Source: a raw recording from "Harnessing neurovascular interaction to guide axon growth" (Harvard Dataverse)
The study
The authors grow microvessels from human brain endothelial cells (hCMEC/D3) and GFP-labelled human brain pericytes in a collagen/hyaluronan hydrogel inside a microfluidic device, and study the vessels' barrier and their relation to growing axons. No neurons are described in this assay.

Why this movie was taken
It is one of many stage positions recorded for a barrier assay, in which 4-kDa FITC-dextran is perfused through the gel, outside the vessels, with or without thrombin. Here the gel was, judging by the file name, grown without flow and perfused at 1 µL/min; no thrombin is named. Day 5 is from the paper. Single panel, one confocal plane, 488 nm fluorescence in grey: GFP (bright cells) and dextran (diffuse) share the channel; endothelial cells are unlabelled, and dye-excluding cells or lumens look dark. 61 frames, 60 s apart, 60 min; 0.82 µm/pixel (field about 630 µm). Time 0 is frame 1; when perfusion began is not recorded. Smoothed and shrunk, fixed contrast, gamma 0.7, not registered, so gel or focus drift can move cells or take them out of plane. An abrupt view change at frame 57 is an imaging artefact (inferred sample or focus shift). The field need not contain a lumen.

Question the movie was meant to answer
How does dextran fluorescence change over time in the gel and inside any vessel lumens, without thrombin?

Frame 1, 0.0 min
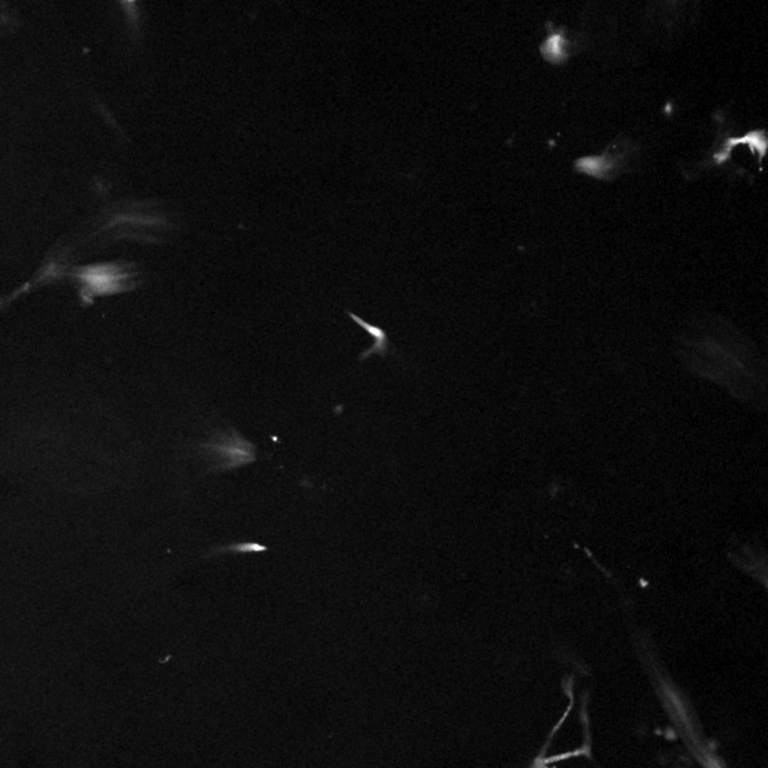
This gel is a simplified brain microvessel bed: unlabelled endothelial cells that can assemble into tubes, and GFP-labelled pericytes that can settle against those tubes, within a collagen/hyaluronan matrix. In brain capillaries, tight junctions between endothelial cells restrict passage of small solutes, and pericytes help maintain that seal. The assay reverses the usual direction of the test: 4-kDa dextran, small enough to move readily through hydrated gel, arrives from outside the vessels, so a sealed lumen should stay dark while the surrounding matrix brightens, and a leaky or open one should fill.

At this moment the matrix holds little detectable dextran. The gel between cells is nearly black, with at most a faint haze on one side, so unlabelled endothelium and any lumens cannot yet be told from empty gel. The pericytes are sparse and varied: several extend long, thin or branched processes, as expected of cells gripping a fibrous matrix, while others are compact, and blurred ones probably lie partly out of plane. One bright pericyte curves around a small dark gap, which could be a vessel, an unlabelled cell or simply dye-free gel. Small bright specks are probably cell fragments or process tips.

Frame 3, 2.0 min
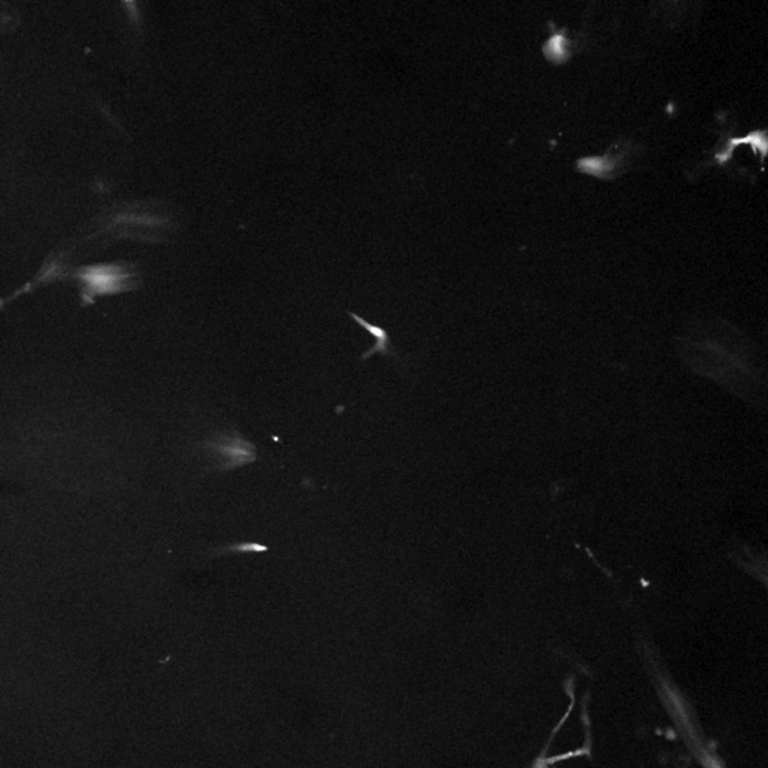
Dextran is entering the matrix. The gel between pericytes brightens slightly at each minute, most on the side where the first haze lay, while the far side near the curved pericyte stays darkest. That slope suggests the dye is spreading in from one side. In water-rich gels, a 4-kDa dextran typically diffuses one to two hundred micrometres in two minutes, so diffusion alone could produce this shallow gradient. Slow perfusion through the gel may add to it, and the frames cannot separate the two.

As the gel fills, cells that exclude dye should begin to show as shadows. A very faint dark patch is emerging just below the bright, spindle-shaped pericyte, and another lies at the edge on the dye-rich side. They may be unlabelled endothelial cells or lumens, but contrast is still too low to say which. The pericytes keep their shapes and shift together by only a micrometre or two, which is gel or stage drift and not migration.

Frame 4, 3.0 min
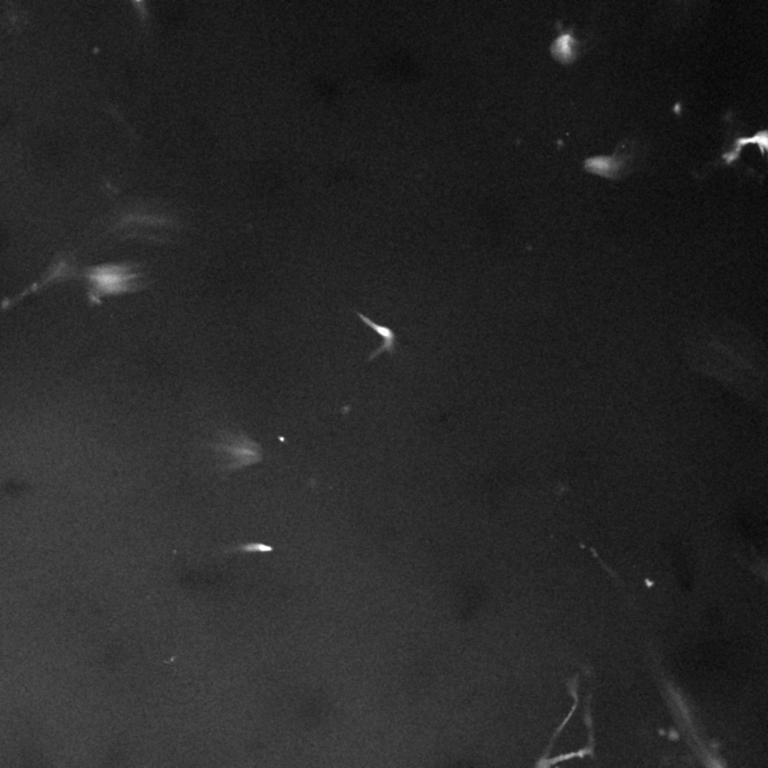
Dextran delivery to the matrix has sped up: the gel brightens more in this one minute than in the two before it, and the far side, near the curved pericyte, still lags. A faster rise on the same slope suggests a denser part of the dye front is arriving, by diffusion and probably some flow through the gel.

With more dye around them, dye-poor regions now show as shadows. The patch below the spindle-shaped pericyte and the one at the dye-rich edge have sharpened, and fainter ones appear across the field, including beside the long pericyte process. Most are tens of micrometres wide, soft-edged and not clearly tubular. They are probably unlabelled endothelial cells or clusters partly out of plane, and sealed lumens remain possible.

The pericytes keep their shapes but are carried away from the dye-rich side along one axis, by about 5–7 µm in most of the gel and only 2–3 µm near the long pericyte process. The cells ride with a matrix that shifts unevenly and without visible rotation, so the soft gel is probably being strained, perhaps by the same push of fluid that brings the dye; a rigid stage shift would move all cells equally.

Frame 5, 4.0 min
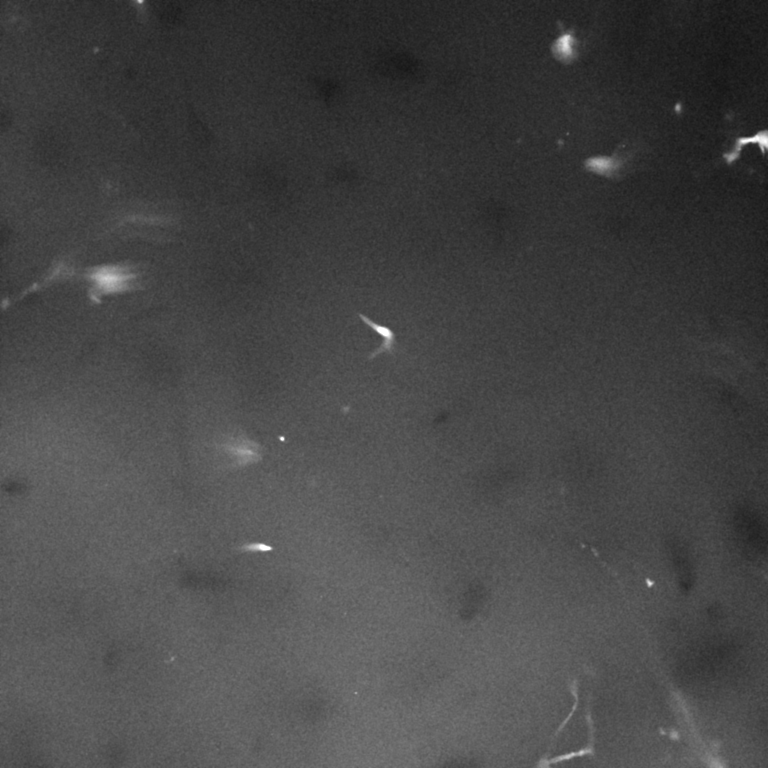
Dextran is now flooding the matrix. The gel brightens more in this minute than in the last and across the whole field, though it stays dimmest toward the curved pericyte. The brightest zone now reaches well into the middle of the gel, so the dense part of the front has probably advanced by diffusion with some flow.

The dye reveals more of the unlabelled cells as shadows. The smallest compact one is roughly 10–15 µm across, about the size of a single cell. A two-lobed one and an elongated one near the long pericyte process, some 35–45 µm long, could be touching endothelial cells or short cords. None shows a clear wall around a lumen, so barrier function cannot be judged yet. The shadows also brighten somewhat, but out-of-focus dye above and below could account for that.

The pericytes barely move. Their faint processes fade mainly because dextran now shares their channel, so this is no evidence of retraction.

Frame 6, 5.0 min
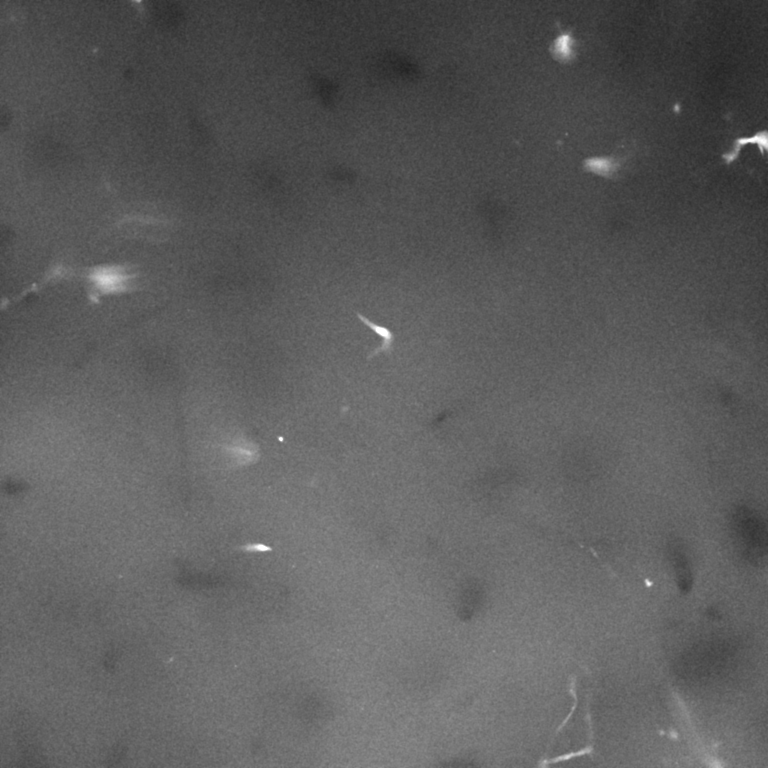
Dextran is still filling the matrix as fast as in the minute before, and the fastest rise has moved forward. The gel just beyond the central forked pericyte, away from the side first reached, gains most this minute and closes much of its gap to the dye-rich side, so the slope across the lower and middle gel is flattening. The margin that includes the curved pericyte clearly lags. This is what a front passing through permeable gel should look like, by diffusion with or without slow flow.

The unlabelled cells gain contrast because the dye around them rises faster than the signal within their outlines. The elongated shadow and its larger neighbour at the edge stand out most, and two far-side shadows are now distinct. The small compact one shows a faint tapered extension, suggesting a spread cell. This fits dye exclusion by cell bodies, but no shadow has a resolvable wall and lumen, so it does not yet show a sealed vessel barrier.

The pericytes keep their shapes and settle back by only about 1 µm, so the gel is still held in its displaced position.

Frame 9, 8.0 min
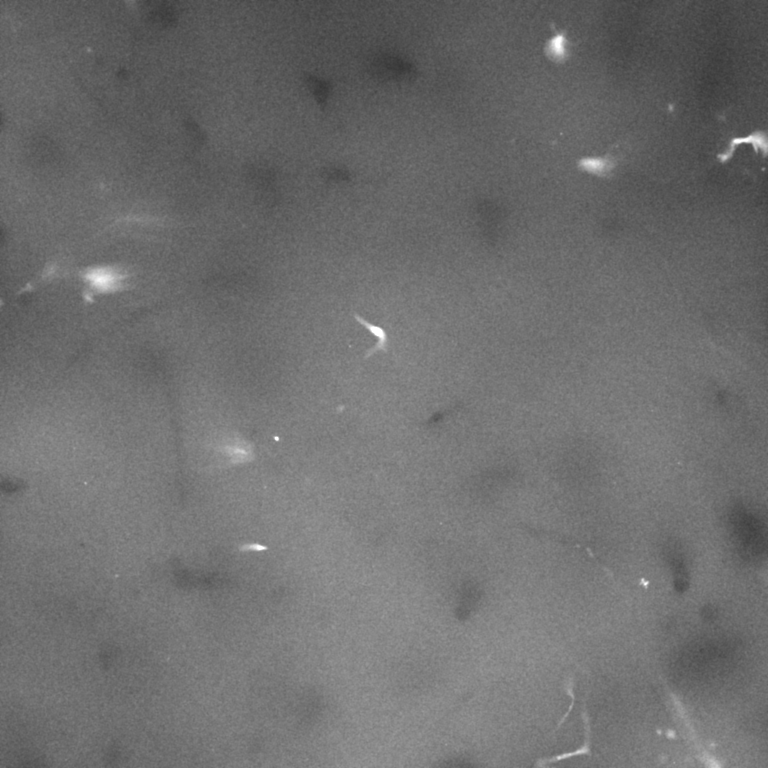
Dextran keeps filling the matrix, but the steep phase has ended abruptly: the gel now gains each minute only about a quarter of what it gained in the minute before this interval. The lower and middle gel rises modestly and the lagging far side gains most, so the slope is shrinking, although the gel around the curved pericyte is still among the dimmest.

As loading slows, the matrix recoils. The pericytes and shadows move together about 3–5 µm back toward the dye-rich side, mostly within the first minute, undoing most of their earlier displacement; cells near the long pericyte process again move least. A soft gel that is pushed and then springs back suggests a brief pulse of pressure or flow during the steep phase, with diffusion or slower flow supplying dye afterwards. The pressure itself is not recorded.

The fuller background reveals finer dye-excluding structures. The small compact cell now shows thin tapered ends, and a thin dark strand has become clearer, running into the beaded pericyte process near the elongated shadow. It is probably an unlabelled cell process, or perhaps a gel fibre; it shows no open lumen. The wider shadows brighten with the gel yet stay darker than it, so dye-excluding cells cannot be separated from sealed lumens under out-of-focus dye. The process of the left-hand pericyte partly fades, probably through focus drift and rising background rather than retraction.

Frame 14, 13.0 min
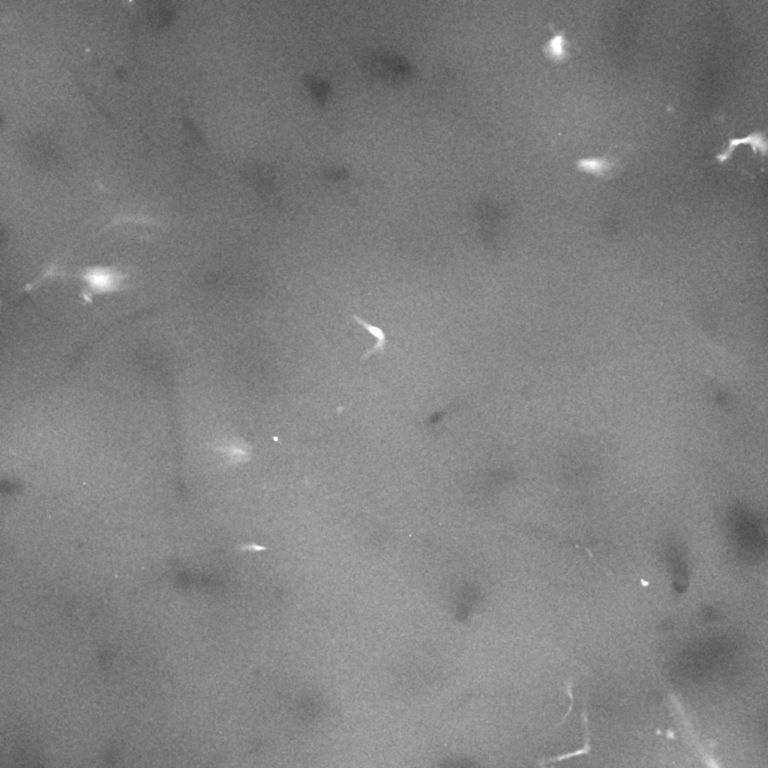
Dextran is now topping up the matrix slowly. Five minutes add only a modest, gradual rise, smaller per minute than during the steep phase, so the difference driving dye into this field is probably shrinking. The gel between the central forked pericyte and the curved one keeps gaining, but the curved pericyte still sits in the dimmest zone, so the field has not equilibrated.

The unlabelled shadows remain darker than the gel, with no sudden filling. That fits continued dye exclusion, but without a resolved wall and lumen it cannot show that a vessel is sealed.

Long, thin dark lines, some about 100 µm, are clearer below the left-hand pericyte. They could be unlabelled cell processes or folds or fibres in the gel. The strand near the beaded pericyte process now seems to continue past it, so the two may only cross.

The left-hand pericyte's process is clearer again, supporting focus drift over retraction. The other pericytes hold their shapes and positions to within a few micrometres.

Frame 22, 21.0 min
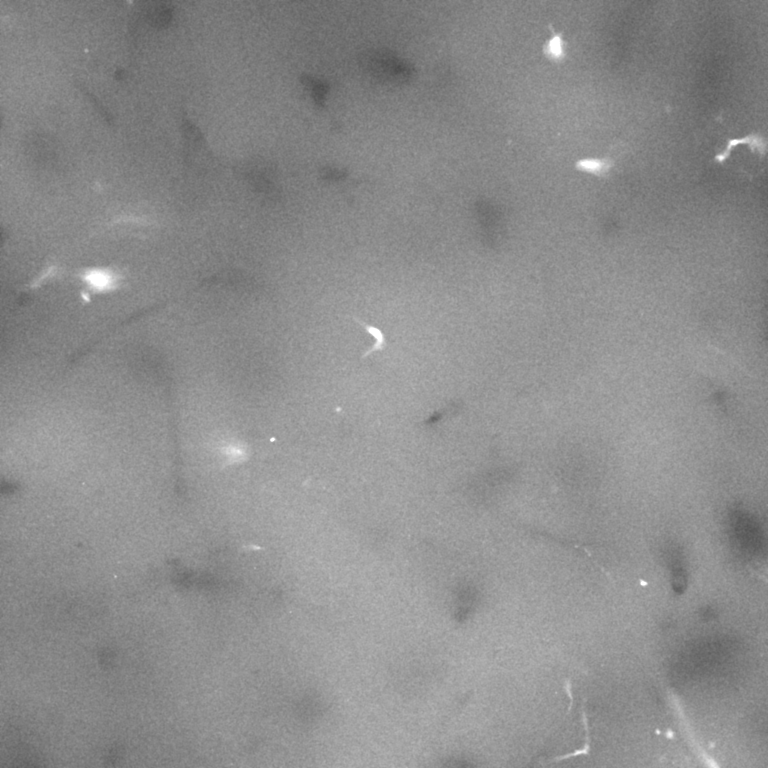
Dextran is still loading the matrix, but slowly. Over eight minutes the gel rises gradually by about 15%, most clearly between the central forked pericyte and the curved one. The whole margin that includes the curved pericyte stays dim, but the differences across the field have almost stopped changing. Any remaining gradient, maintained by diffusion, slow flow or both, therefore closes only slowly, and fixed dye-poor structures above or below the plane may explain part of it.

The unlabelled shadows persist and none fills abruptly. Several sharpen, including the small compact cell with its tapered extension, as expected of dye-excluding cell bodies. The dark line below the left-hand pericyte now appears as an arc, with a fainter, separate segment beyond it. It could be an elongated endothelial process or cord, or a gel fold; without paired walls or a lumen, it says nothing about barrier tightness.

The small spindle-shaped pericyte fades gradually and the central forked cell's upper arm dims, while the uppermost compact pericyte sharpens. These opposite changes with little lateral movement suggest a slow focus or gel-height shift; bleaching or retraction alone would not explain them.

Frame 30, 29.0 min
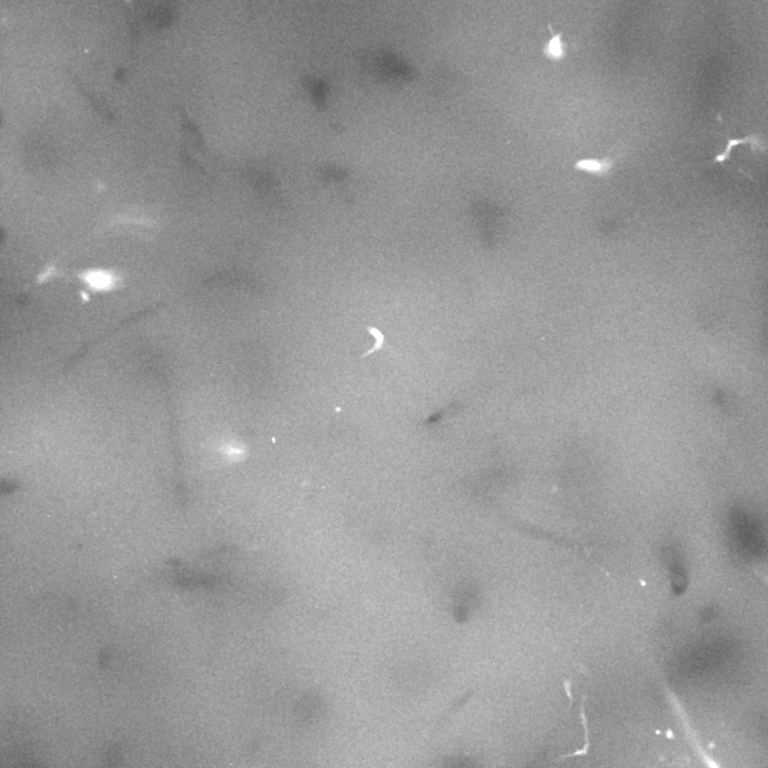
Dextran is still accumulating in the matrix, steadily and almost evenly. Eight minutes add about 10% everywhere, with no new front and no further flattening of the slope. Dye supply has therefore not yet caught up, but this field is no longer filling from one side: the concentration around it, in the supply or in deeper gel, is probably still rising. The fixed dim regions, including the one around the curved pericyte, more likely reflect dye-poor structures out of plane or uneven detection than a gradient being closed.

The unlabelled shadows stay darker than the gel and none fills, which fits continued dye exclusion by cells. The elongated shadow near the beaded pericyte process ends in a rounded, dark-rimmed lobe about 15 µm across with a paler band inside. This could be a rounded cell body, the gap between two cells or a small lumen seen end-on, and one plane cannot tell which. Above the left-hand pericyte a second dark line comes into view beside an existing one.

The central forked pericyte loses its faint upper arm and the small spindle-shaped pericyte disappears gradually, while the dark strand beside the beaded process becomes clearer and the curved pericyte looks crisper. These mixed changes, with cell bodies staying in place, support slow axial drift better than coordinated retraction.

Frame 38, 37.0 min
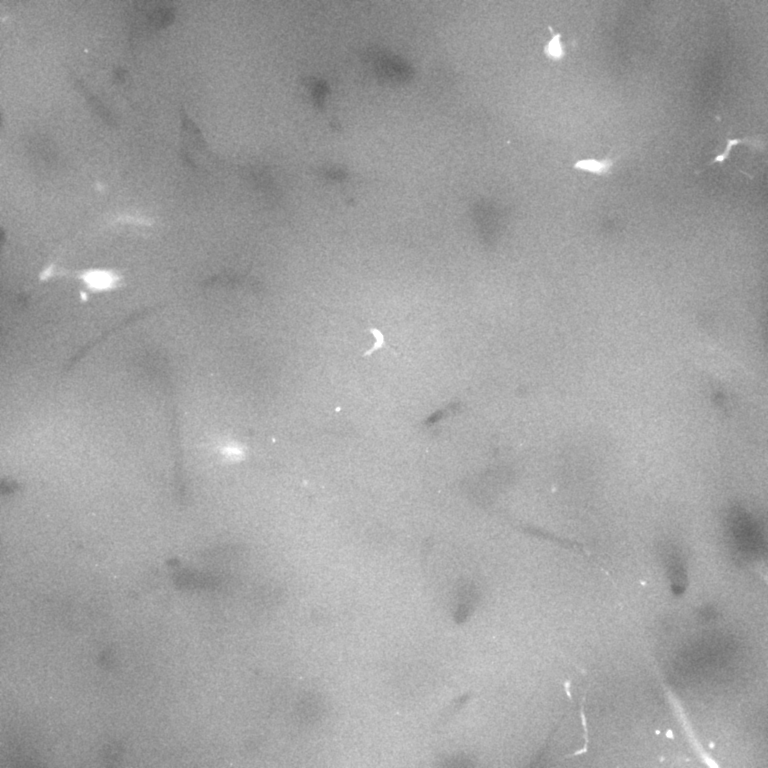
Dextran continues to build up in the matrix at about the same slow rate, adding roughly another 10% in eight minutes, evenly across the field. Supply and gel are therefore not yet in balance. The dim region around the curved pericyte keeps the same share of the signal, so it behaves like a fixed feature and not like gel still catching up. No unlabelled shadow fills, which fits continued dye exclusion but still does not test a vessel wall.

The unlabelled cells give up more of their shape. The small compact cell now shows its whole tapered length, roughly 35 µm, like a spread cell. The strand near the beaded pericyte process has sharpened gradually into a straight segment of about 50–60 µm that fades near where the beads begin; contact or chance alignment are both possible. The rounded lobe on the elongated shadow now has a darker, larger tip, yet a weak paler band remains above it. The band holds about three quarters of the gel's signal, as before, so it is not filling, and a cell body, a gap or a small lumen all remain possible.

The left-hand pericyte's process is more clearly joined to its body by a thin bridge. With cell bodies in place, slow axial drift probably explains this better than regrowth.

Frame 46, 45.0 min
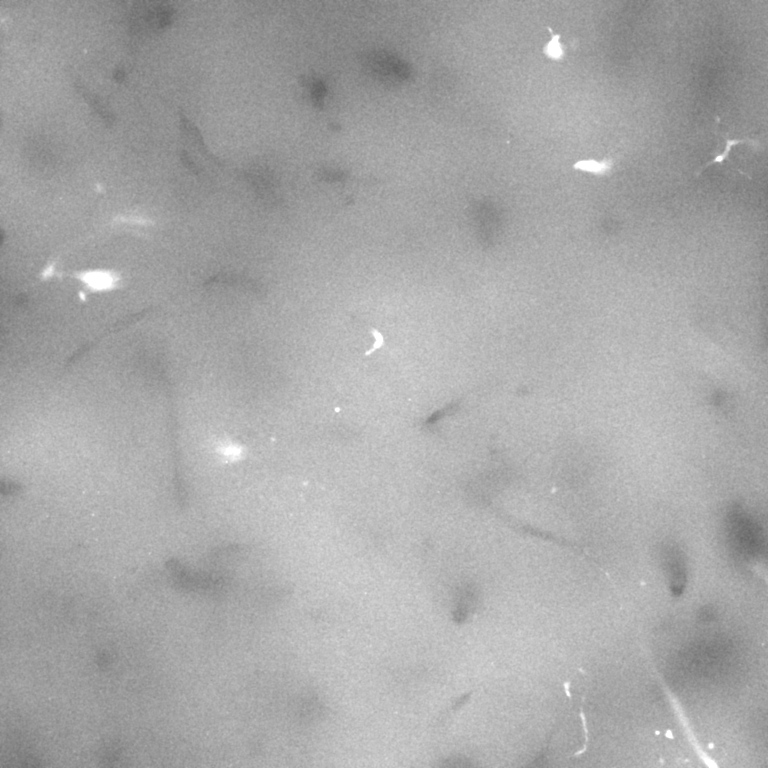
Dextran still rises in the matrix, now more slowly: these eight minutes add about 6%, spread across the field, and almost nothing in the last two or three of them. Supply and gel are probably only now reaching balance. The fixed dim region around the curved pericyte remains. No unlabelled shadow fills. Dye exclusion by cells therefore persists, but with no resolved wall and lumen this says nothing firm about a vessel barrier.

The strand near the beaded pericyte process shows more of its length, now about 85–90 µm, curving back to the edge of a broad, faint shadow. This favours an unlabelled cell's process leading from a cell body over a gel fibre, though chance overlap remains possible. The beads nearest the strand are now faint, so contact with the pericyte is still unproven. The small compact cell's tapered end also trails farther into the gel.

The curved pericyte's fine side branches stand out better, one of them gradually brightening, and the left-hand pericyte's bridge also grows clearer. Because cell bodies stay in place, continued slow axial drift probably exposes existing processes, although some true extension cannot be excluded.

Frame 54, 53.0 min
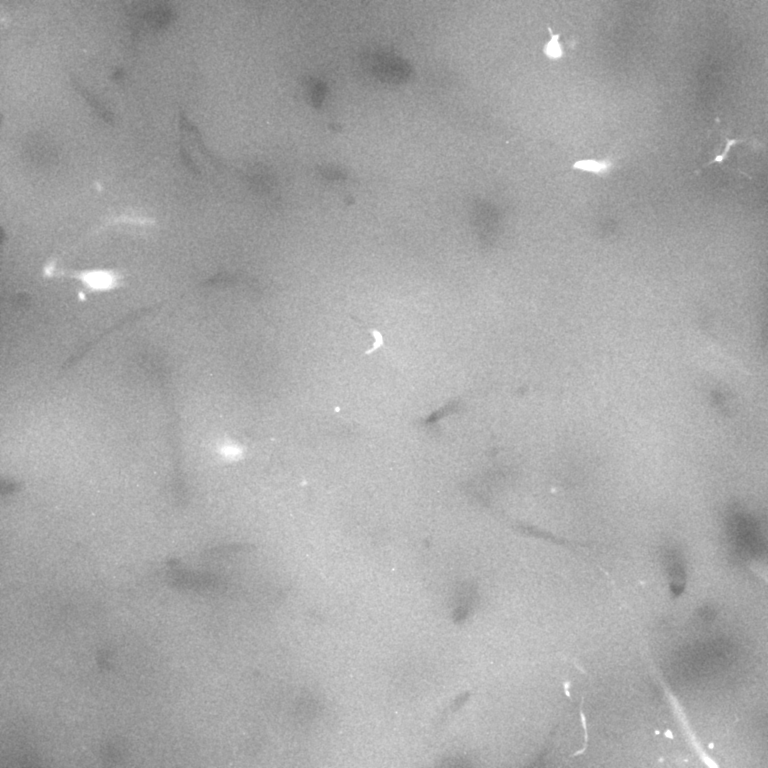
Dextran supply and the matrix have reached balance: over eight minutes the gel shows no net rise, peaking in the first minute or two and then slipping by only 1–2%, and no shadow fills abruptly. The dim region around the curved pericyte remains.

The unlabelled cells gradually show more of their processes. The broad shadow in the lower left gel gains a crisper upper arm, and the arc below the left-hand pericyte persists near a neighbouring shadow, which fits an elongated cell process or cord better than an isolated fold. Above that pericyte, the two dark lines that came into view earlier still border a narrow loop about 10–15 µm wide, with dye close to gel level between them. This could be gel between two processes or, less certainly, an open or leaky lumen; one plane cannot distinguish them.

The left-hand pericyte's bridge brightens further, and the curved pericyte's fine branches stay visible. These are slow changes in one direction on cells whose bodies do not move, so continued axial drift is the likelier cause, but slow growth of the bridge cannot be excluded from one plane.

